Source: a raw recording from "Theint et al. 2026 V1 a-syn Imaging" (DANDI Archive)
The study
Thy1-jRGECO1a mice received alpha-synuclein pre-formed fibrils, which seed aggregates, or a control solution in primary visual cortex (V1), and were imaged awake through a cranial window over the following months, to ask how cortical alpha-synuclein pathology affects spontaneous and visually evoked activity.

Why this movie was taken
It is one of many recordings, not chosen for what it shows. Mouse 323, awake and head-fixed, 4 months after injection; fibril or control is not stated. Two-photon imaging of upper-layer V1; jRGECO1a brightens when neurons and their processes fire and does not report aggregates. Left: fluorescence, fixed contrast. Right: same field, dF/F above each pixel's 30th percentile in this clip, black 0% to white +60%; faint flickering grain is photon noise. By protocol, gratings drifting in one of 8 directions were shown to the opposite eye for 1 s, with 3 s of gray screen between; onset times and directions are not in the file. The clip covers 0 to 59.6 s (raw frames 287-886 of 1500, 10 Hz, 4 averaged, so 0.4 s per frame); 1.1 µm per pixel. Frames are rigidly aligned, edge-trimmed and smoothed; motion in depth and bleaching are uncorrected. The picture may be rotated or mirrored.

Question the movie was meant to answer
Where and when does calcium fluorescence change in this V1 field while gratings are presented, and how do any changes vary over time?

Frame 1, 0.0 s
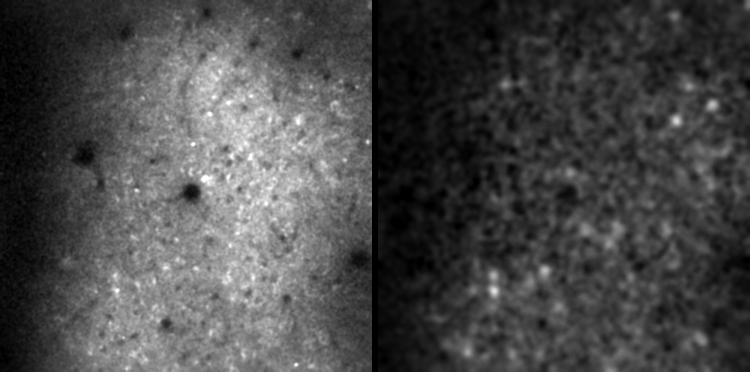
In upper-layer V1 of an awake mouse, excitatory neurons expressing jRGECO1a sit within a dense felt of dendrites and axons. When a neuron spikes or a process is strongly driven, calcium enters through voltage-gated channels and, at synapses, NMDA receptors. The sensor binds it and brightens, then fades quickly: in V1 cells of Thy1-jRGECO1a lines the half-decay is 0.11-0.18 s [PMC6181368]. Each 0.4 s frame therefore blurs individual spikes together. In mouse V1, many neurons respond preferentially to particular grating directions, while arousal and locomotion shift activity more broadly. The experiment asks how visual and spontaneous activity behave months after injection. Alpha-synuclein aggregates could disturb synapses and excitability, but this mouse's treatment is unknown and aggregates are invisible here.

The labelled tissue is mostly neuropil, with bright puncta and small rings with dark centres. The rings are probably somata whose nuclei lack sensor, which puts the plane in upper layer 2/3 rather than layer 1. Some puncta may be boutons or dendrites cut across; others may be sensor stored in lysosomes, known in these lines [PMC6181368]. The larger round voids are probably vessels in cross-section.

At this moment the neuropil is broadly active, about 15% above its baseline across the labelled field. A handful of small sites stand well above it, including two separated pairs. One frame cannot distinguish spontaneous firing from a grating response.

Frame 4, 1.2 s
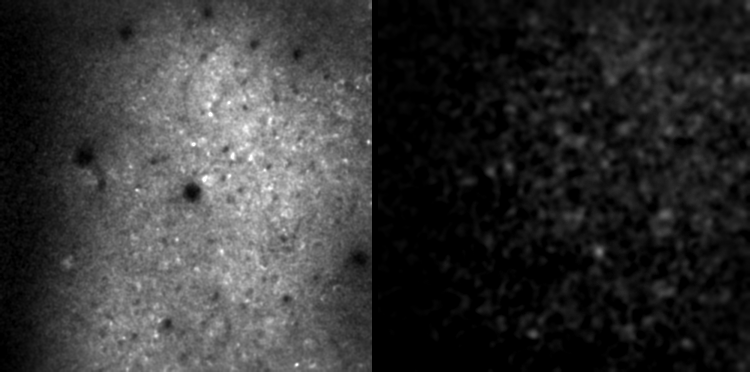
The neuropil quiets over this second, ending the broad elevation present at the start. Its diffuse signal drops from about 15% to 6% above baseline within the first 0.4 s and sinks to about 4% by 1.2 s, remaining slightly higher on the side away from the dim field edge. Shared synaptic and axonal input that stops, followed by calcium clearance and release from the sensor, would produce this decline. The sensor is fast enough for it, with a half-decay of 0.11-0.18 s in V1 cells of these lines [PMC6181368].

The brightest initial sites, including both pairs, lose their signal by 0.4 s, while different isolated sites brighten. One is elevated at 0.4 and 0.8 s, then fades; another appears at 0.8 s and is stronger at 1.2 s. These are probably brief events in separate small somata, boutons or dendritic segments, not a population response. Without stimulus times, neither they nor the decline can be tied to a grating.

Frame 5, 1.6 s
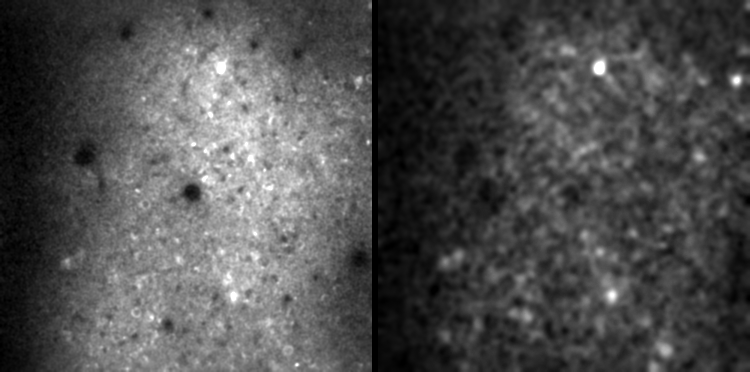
The V1 network switches from quiet to broadly active within one 0.4 s frame: neuropil signal rises from about 4% to 17% above baseline through nearly all the labelled field, most weakly at the dim edge, while the larger vessels stay comparatively dark. A shared volley of synaptic input and axonal firing would do this, driven by a grating, arousal or spontaneous activity; without onset times these cannot be separated.

A few compact sites rise far above that background. Three are especially strong, and at roughly 10-15 µm across are probably small somata. The site active at 0.8-1.2 s persists and strengthens to about 40%, now among several active neighbours.

Ring-shaped profiles, probably somata with sensor-poor nuclei, are clearer as their cytoplasm brightens, as expected in upper layer 2. Fine puncta stay as sharp as before, so the jump is calcium rather than a change of focus.

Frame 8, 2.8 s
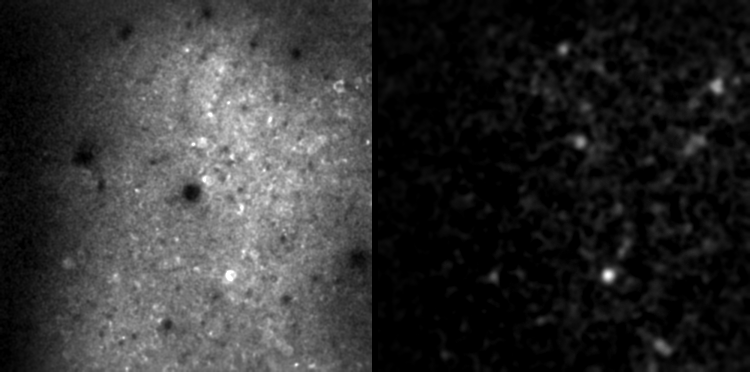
The V1 network falls back to quiet, while a few neurons stay active or brighten as the shared signal falls. The neuropil remains about 15% above baseline at 2.0 s, falls to about 10% by 2.4 s and 2% by 2.8 s, as expected if common input tapers off and calcium is cleared. An episode this short could fit a 1 s grating, but also a spontaneous or arousal-linked volley.

The strongest site of the initial volley stays high through 2.0 s, dims at 2.4 s and is gone by 2.8 s, consistent with ended firing plus sensor decay. A ring-shaped neuron, about 20-25 µm from another of the early strong sites, takes the opposite course: it stands out at 2.4 s and is the brightest site at 2.8 s. Its dark centre, probably a sensor-poor nucleus, makes a soma likely. Another ring becomes clear near the field edge at 2.8 s. These cells probably fire later than the volley; fine puncta around them keep their sharpness, so they have not simply moved into focus.

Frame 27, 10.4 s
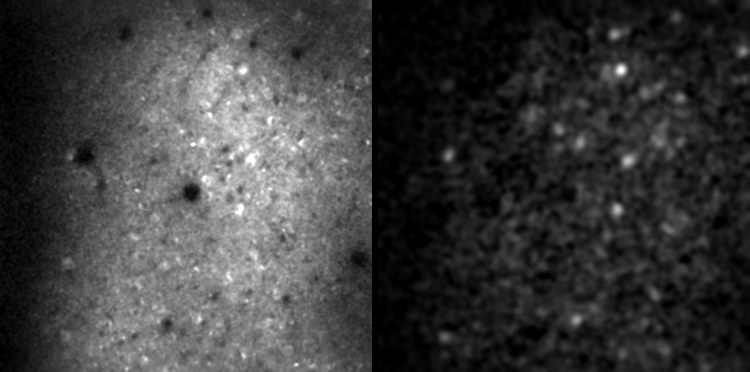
The V1 network drops to silence at 3.2 s, then runs through several more broad rises, with a largely different set of neurons standing out each time. The neuropil is raised at 3.6-4.4 s, dips at 4.8 s, is up again from 5.2 s and peaks about 11% above baseline at 7.2 s. It has a brief bump at 8.4 s, is low at 8.8-10.0 s and rises again at 10.4 s. Shared input recurring at intervals nearer 3 s than 4 s would do this, so these volleys do not simply follow the grating cycle.

Beneath the volleys, two sets of somata take turns. Some are up at about 3.6-4.4 and again at 7.2-8.0 s; others at about 5.6-6.8 and 9.2-9.6 s. Within each set the spacing is close to the 4 s cycle, so gratings may already be setting the timing, though two rounds are thin evidence.

Some single sites recur: one probable soma is bright at 6.0-6.4 s and again at 10.4 s, and the ring near the field edge at 2.8 s returns at 9.2-9.6 s with several close neighbours while neuropil is low. The brightest ring at 2.8 s, by contrast, is gone by 4.0 s.

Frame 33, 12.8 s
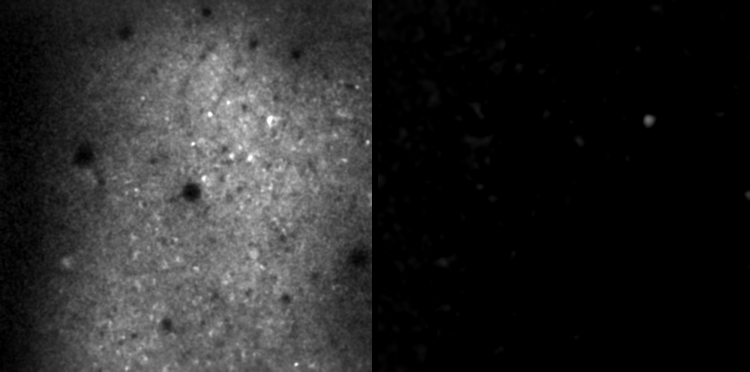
The V1 network ends its latest broad episode in two waves, then drops into its deepest quiet so far. The sites standing out at 10.4 s mostly fade by 10.8 s, but one probable soma outlasts its neighbours. The neuropil dips to about 3%, then rises to about 11% above baseline at 11.6 s, when a tight cluster of small sites toward the dim edge and one separate strong site brighten. Renewed input that recruits a different local group could do this.

By 12.0 s nearly all the signal is gone; it partly returns at 12.4 s and is lowest at 12.8 s. Measured against that lowest level, a good third of the 11.6 s signal is still present at 12.0 s, which ended firing and the sensor's fast release allow [half-decay 0.11-0.18 s, PMC6181368]. Fine puncta and vessels hold their sharpness, so a shift of focus is not needed. The small rebound at 12.4 s is probably a fresh, weak volley.

One compact profile, probably a soma, resists the fall: it holds about 15% above its baseline from 12.4 to 12.8 s while the neuropil around it sinks, as modest local firing would produce.

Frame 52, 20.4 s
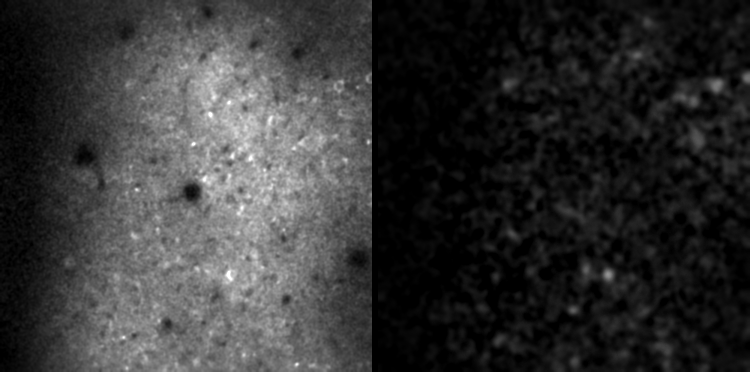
The V1 network produces a volley at 15.6-16.4 s, nearly falls silent at 16.8 s, then builds another episode through 18.8 s, carried more by single cells than by neuropil. Neuropil reaches about 8% above baseline at 15.6 s but only about 6% at 18.4 s, when it is raised mainly across one half of the field. About a dozen compact sites, several probably somata, are up at 16.4 s, and a mostly different dozen or so at 18.0-18.8 s, as expected if shared input brings selected neurons to threshold. The soma that resisted the fall at 12.8 s is quiet by 13.6 s.

One strong soma is the clearest regular. It rises to about 55% at 14.4-14.8 s, is at baseline at 16.8-17.6 s and returns at 18.0-18.8 s; it was also active near 6 and 9-10 s. Four appearances in successive 4 s cycles fit a response paced by the gratings better than chance firing, although the stage of the stimulus that drives it is unknown.

The brightest cell at 18.0 s, ring-shaped with a probable sensor-poor nucleus, keeps a looser rhythm: it is strong at 14.8, 16.0 and 18.0 s, gone by 18.8 s and weakly back at 20.4 s. Renewed firing best explains this, since fine structure around it stays in focus.

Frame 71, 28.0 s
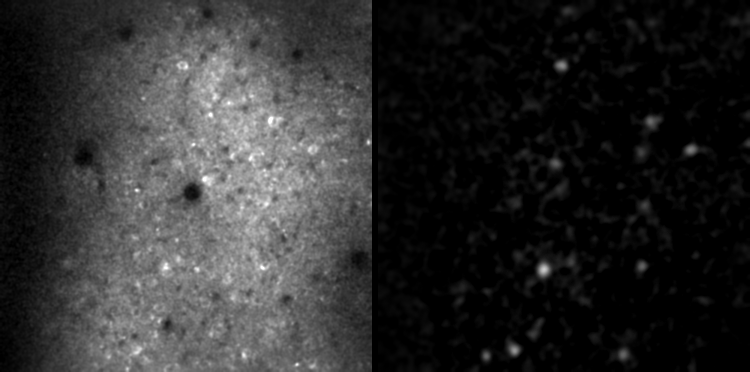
The V1 network alternates between near silence, local firing and broad volleys. Neuropil is almost dark at 21.6 s, then a few cells fire at 22.0-22.4 s over quiet neuropil, among them the strong soma of 14.4 and 18.0-18.8 s. The broadest rise comes at 24.4 s, to nearly 10% above baseline with five intense, widely spaced sites; it is gone by 24.8 s, an abrupt stop that the fast sensor can follow.

At 25.6 s neuropil is low again, yet the same strong soma is very bright beside a weaker neighbour, having come on at 25.2 s, about 4 s after its last appearance began. A second site, with a short attached process, resembles a soma and dendrite. Selective input could make these cells fire without recruiting the shared network.

Neuropil then rises to 7-8% at 26.0-26.8 s. The strong soma dims but remains active, and the ring-shaped cell active at 20.4 s is strong again, probably recruited by the shared input.

By 28.0 s neuropil has fallen, but about ten scattered sites, some ring-shaped, stand out, probably cells firing after the shared input has ended. One lies about 15 µm from the strong soma, which is now quiet. The recurring soma keeps to the 4 s cycle; the volleys do not.

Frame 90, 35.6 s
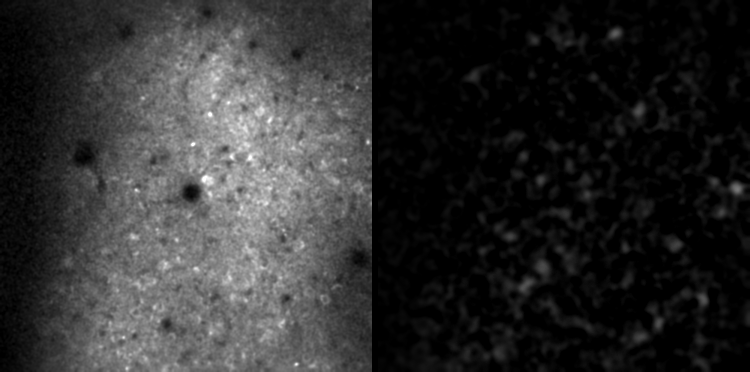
One probable soma fires strongly twice in V1, first almost on its own and then with other cells. At 29.2 s it is by far the brightest site while neuropil is low; by 30.4 s it has faded, after about a dozen other sites flared at 30.0 s. A broad volley follows at 31.6 s, the largest neuropil rise here at about 10% above baseline, but it recruits few strong sites and leaves this soma silent. After near silence at 32.0-32.4 s, the same cell is intense again at 33.2 s, now with four other strong, widely spaced sites over moderately raised neuropil. It dims at 34.4 s and is gone by 35.6 s.

Its position about 15 µm from the 28.0 s site shows it is also the 25.6 s cell, so it has now come on in seven successive 4 s cycles since about 6 s. A soma that keeps this interval, skips the largest volley and recurs in the same place is most simply paced by the gratings, although an intrinsic rhythm cannot be excluded from this cell alone.

The 33.2 s episode decays unevenly: neuropil dips at 33.6 s and recovers, and one edge site stays intense at 34.4 s, while most other strong sites are already lost. Those cells probably stop before the remaining input does.

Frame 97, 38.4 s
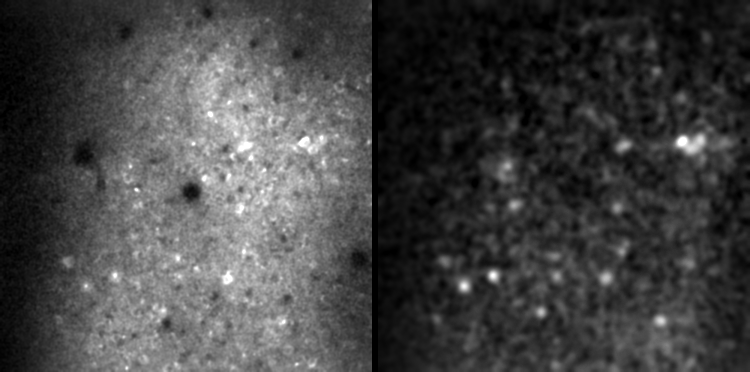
The V1 network produces two broad episodes only 2 s apart, recruiting mostly different cells. After quiet at 36.0 s, neuropil rises to about 7% at 36.4 s with a few scattered strong sites; most fade by 36.8 s. Neuropil is low by 37.2-38.0 s, then jumps to about 12% at 38.4 s with about a dozen compact sites, including a separated pair toward the dim edge. Two population volleys this close cannot both be onset responses on the 4 s cycle; at least one is probably an offset response, spontaneous or arousal-linked.

One probable soma links the two episodes, the same cell that fired at 25.6, 29.2 and 33.2 s. It is strong from 36.8 s, stands almost alone at 37.6 s and is intense at 38.4 s with immediate neighbours. Its dip at 38.0 s is mostly image smear, because even inert puncta blur in that frame, so the cell was probably active throughout. It is up while neuropil is low and again while it is high, and it has come on once more at the 4 s interval, so its drive is not simply the shared volley.

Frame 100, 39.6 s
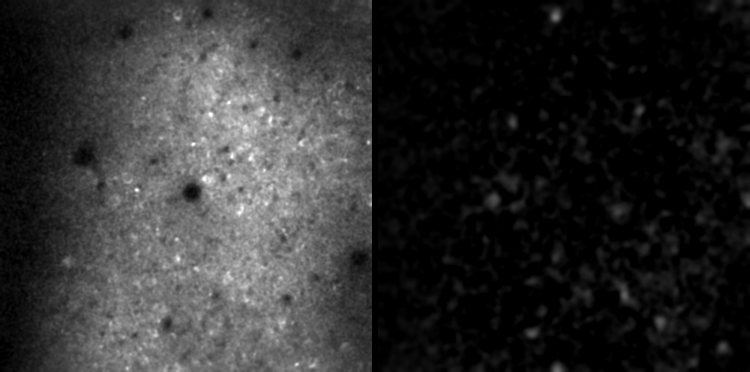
The V1 network lets its second volley die away in stages, reaching near silence by 39.6 s. The pair toward the dim edge fades first, almost lost by 38.8 s, while a probable soma deeper in the field peaks at that point. Continued or later spiking in that cell could explain the delay after the others stop. Neuropil is lower by 38.8 s, changes little at 39.2 s, then drops from about 7% to near baseline by 39.6 s.

The soma linking the two episodes stays strong at 38.8 s, dims at 39.2 s and is gone by 39.6 s. The late-peaking soma also declines in steps, from about 45% above baseline to 26% and then 3%. Both fit ended firing plus calcium clearance.

One small ring at the field margin appears at 39.2 s and outlasts the volley, still well above baseline at 39.6 s. It was also active at 4.0 and 7.2 s, near the same stage of the 4 s cycle, so it probably belongs to a set of cells that fires as the linking soma falls silent.

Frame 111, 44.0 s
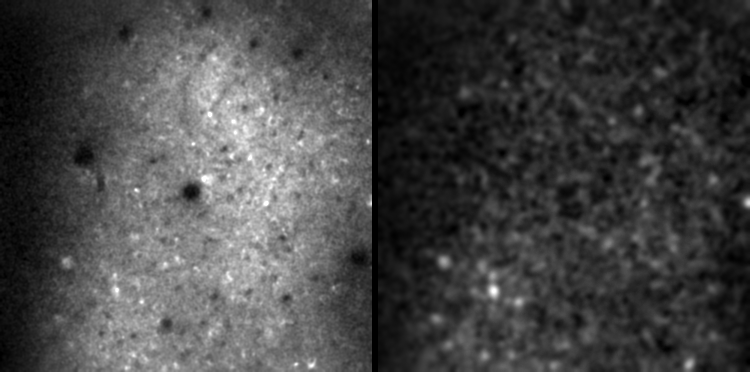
The V1 network drops to its lowest signal so far, then is recruited broadly twice, with one brief, intense local event between. At 40.4-40.8 s almost every site, including the late ring at the margin, is at or below baseline. Fine puncta stay sharp, so this is a true lull in firing with calcium cleared.

Neuropil jumps to about 7% by 41.2 s, along with a probable soma near the dim edge. That cell peaks at 41.2 s, declines in steps through 42.4 s and is active again at 44.0 s. Its body remains visible in the raw fluorescence throughout, so repeated firing is likely. The soma that linked the 36.8-39.2 s episodes, weak at 41.6 s, is by far the brightest at 42.0-42.4 s while neuropil is low, then is lost by 43.2 s, when scattered others appear. It keeps its 4 s interval yet again.

Neuropil then climbs over 43.2-44.0 s to about 12%, and a new cluster nearer the dim edge stands out. A build-up over three frames fits growing shared input. The roughly 3 s spacing of the two rises fits poorly with one onset response per 4 s cycle.

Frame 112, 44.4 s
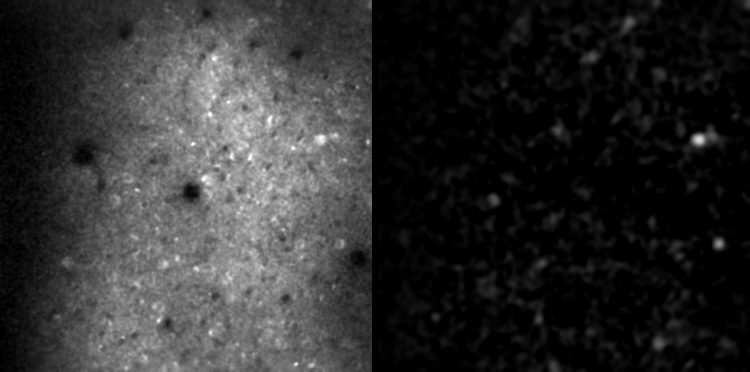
The V1 network's broad recruitment collapses within 0.4 s, leaving a few active cells over nearly silent neuropil. Neuropil falls from about 12% above baseline to almost none, but measured against the deepest quiet, at 40.4-40.8 s, roughly half the signal remains. Ended input, calcium clearance and the sensor's half-decay of 0.11-0.18 s in these lines [PMC6181368] are enough to explain that. Fine puncta and the vessels look as sharp as at 44.0 s, so the 44.0 s rise was a real volley. The cluster nearer the dim edge is almost lost, its strongest site dropping from about 60% to 10%; its cells probably stopped firing before this frame began.

One compact site on the far side from the dim edge, probably a soma, runs the other way, rising from about 20% to 50% beside a weaker neighbour. It probably fires locally as the shared input ends. It lies about 20 µm from the soma that dominated at 42.4 s and is a different cell. The soma active since 41.2 s is back near baseline, though its body is still faintly visible, which suggests its firing has ended.

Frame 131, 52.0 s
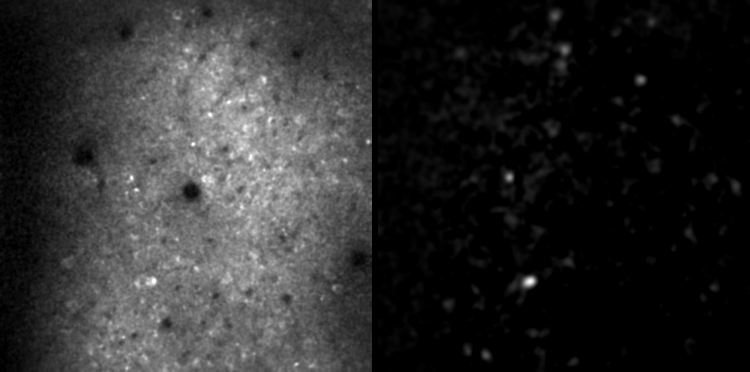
The V1 network swings repeatedly between silence and broad volleys, then falls quiet with one cell still strongly active. Some twenty sites flare at 44.8 s over low neuropil; by 46.0 s signal is at its lowest yet. Neuropil reaches about 9% at 47.6 s, a fresh crowd of sites flares at 48.4 s, and silence returns at 48.8 and 50.0 s. The volley at 50.8 s, about 11%, therefore rises out of a lull rather than building steadily, and neuropil takes until 52.0 s to subside.

Several probable somata take part more than once. Of two adjacent cells bright at 46.8 s, one is intense again at 49.6 s, falls in the 50.0 s lull and is only moderately raised as neuropil peaks, so its firing is not simply tied to the broad volley. A ring-shaped cell near the margin recurs at 46.8, 49.6 and 50.8 s.

The brightest site at 52.0 s has been on since 51.2 s and was active at 47.6-48.0 s, a 4 s spacing. It is silent between, just when the soma of 42.4 s and its set are up (45.2 and 50.4 s). Two sets of cells alternating at the grating interval point to stimulus-paced firing.

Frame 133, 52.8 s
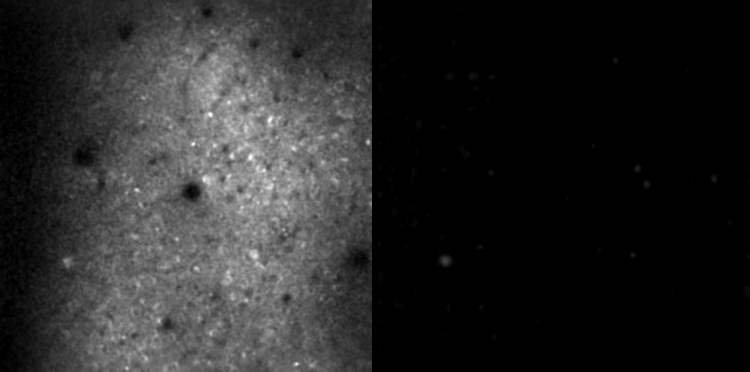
The V1 network sinks into near silence by 52.8 s, after two probable somata take turns as the most active. The strong cell at 52.0 s falls from about 54% to 7% above baseline by 52.4 s, having been on for about 1.2 s. It switched off just as sharply after 48.4 s, at nearly the same stage of the 4 s cycle, so this is probably the scheduled end of its firing followed by fast sensor release; fine puncta around it stay in focus. At 52.4 s a compact cell elsewhere becomes intense. It is almost back to baseline by 52.8 s, yet a dimmer body remains in the raw fluorescence, which favours a brief burst of firing.

Neuropil keeps a mild signal at 52.4 s only toward the dim edge and the adjoining side, then loses it in one frame, as ended input and clearance would produce.

One probable soma near that edge, already faintly outlined at 52.0 s, holds about 15-18% above its baseline while its surroundings fall, so modest late firing is plausible.

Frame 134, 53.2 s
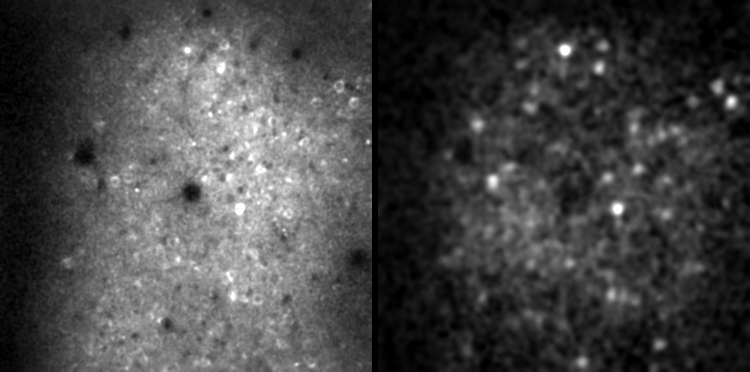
The V1 network leaps from near silence into a broad volley within 0.4 s. Neuropil rises from about 8% below baseline to 13% above it, most clearly in a band between the central vessel and the dim edge, while the two largest vessels stay dark. Some thirty compact sites stand out, four or five of them strongly. A fresh volley of shared input could do this, since the sensor brightens faster than it fades. It comes only 2.4 s after the 50.8 s peak, so the two cannot both be onset responses on the 4 s grating cycle.

Many ring-shaped somata brighten in the raw fluorescence, including a group near the margin far from the dim edge. Fine puncta keep their sharpness across the jump, so these rings are more likely cells filling with calcium than cells moving into focus. The soma near the dim edge that held its signal at 52.8 s brightens a little further, to about 24% above its baseline, joining the volley rather than dropping out.

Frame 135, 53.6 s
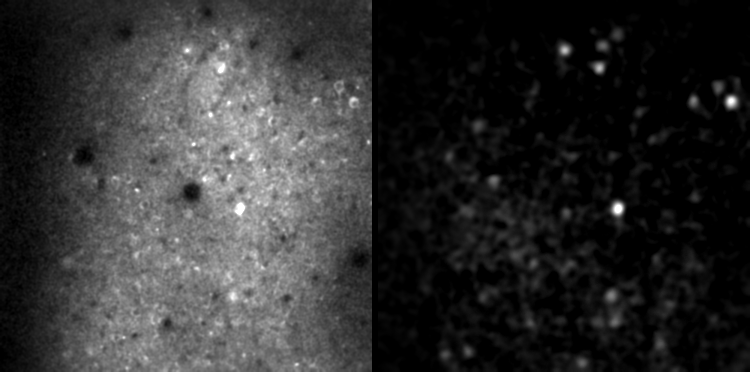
The V1 network's broad volley collapses within 0.4 s, leaving one intensely active probable soma near the central vessel and two small groups of cells still raised. Neuropil falls from about 13% to 2% above baseline and keeps a weak signal mainly between that vessel and the dim edge. Measured against the deepest quiet of the preceding seconds, nearly half the signal remains, so ended input, calcium clearance and fast sensor release account for the fall. Many of the rings that brightened at 53.2 s dim again while fine puncta stay sharp, as expected if most cells fired only briefly.

The soma near the vessel keeps its signal at about 40% through this change, which suggests sustained firing. At the margin far from the dim edge, the brightest ring also stays high, above 70%, and a neighbour brightens slightly. A brief shared input probably recruits many cells at once, while these few receive longer drive or fire long bursts.

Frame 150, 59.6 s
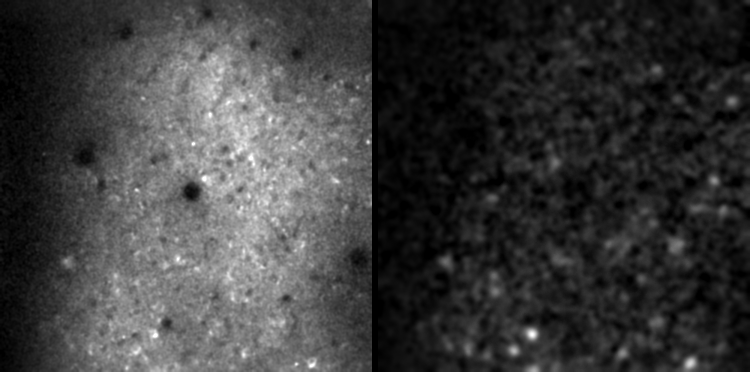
The V1 network falls into near silence, then recruits a spatially restricted group of cells before ending in a broad neuropil rise. The soma near the central vessel stays strong through 54.8 s, over mildly raised neuropil, then fades in steps to about 11% by 55.6 s, fitting ended firing plus calcium clearance.

After a lull at 56.4 s and sparse signals at 56.8-57.6 s, several close-set cells brighten at 58.4 s on one side of the field. Neuropil around them reaches about 15% above baseline but only about 2% on the opposite side, as local input could produce. The brightest was active at 53.2-53.6 s, and a distant probable soma active at 53.6 and 54.4 s also returns, peaking at 58.8 s. Such recurrence after 4-5 s is compatible with grating pacing.

By 59.6 s the cluster has faded while neuropil is raised more widely, to about 8%, as large as several earlier volleys. Another compact site, on since 59.2 s, stands out; it also fired at 7.2-8.0 and 27.2 s, the same part of the 4 s cycle. Fine structure stays in focus, so the turnover is probably a change in which cells fire.

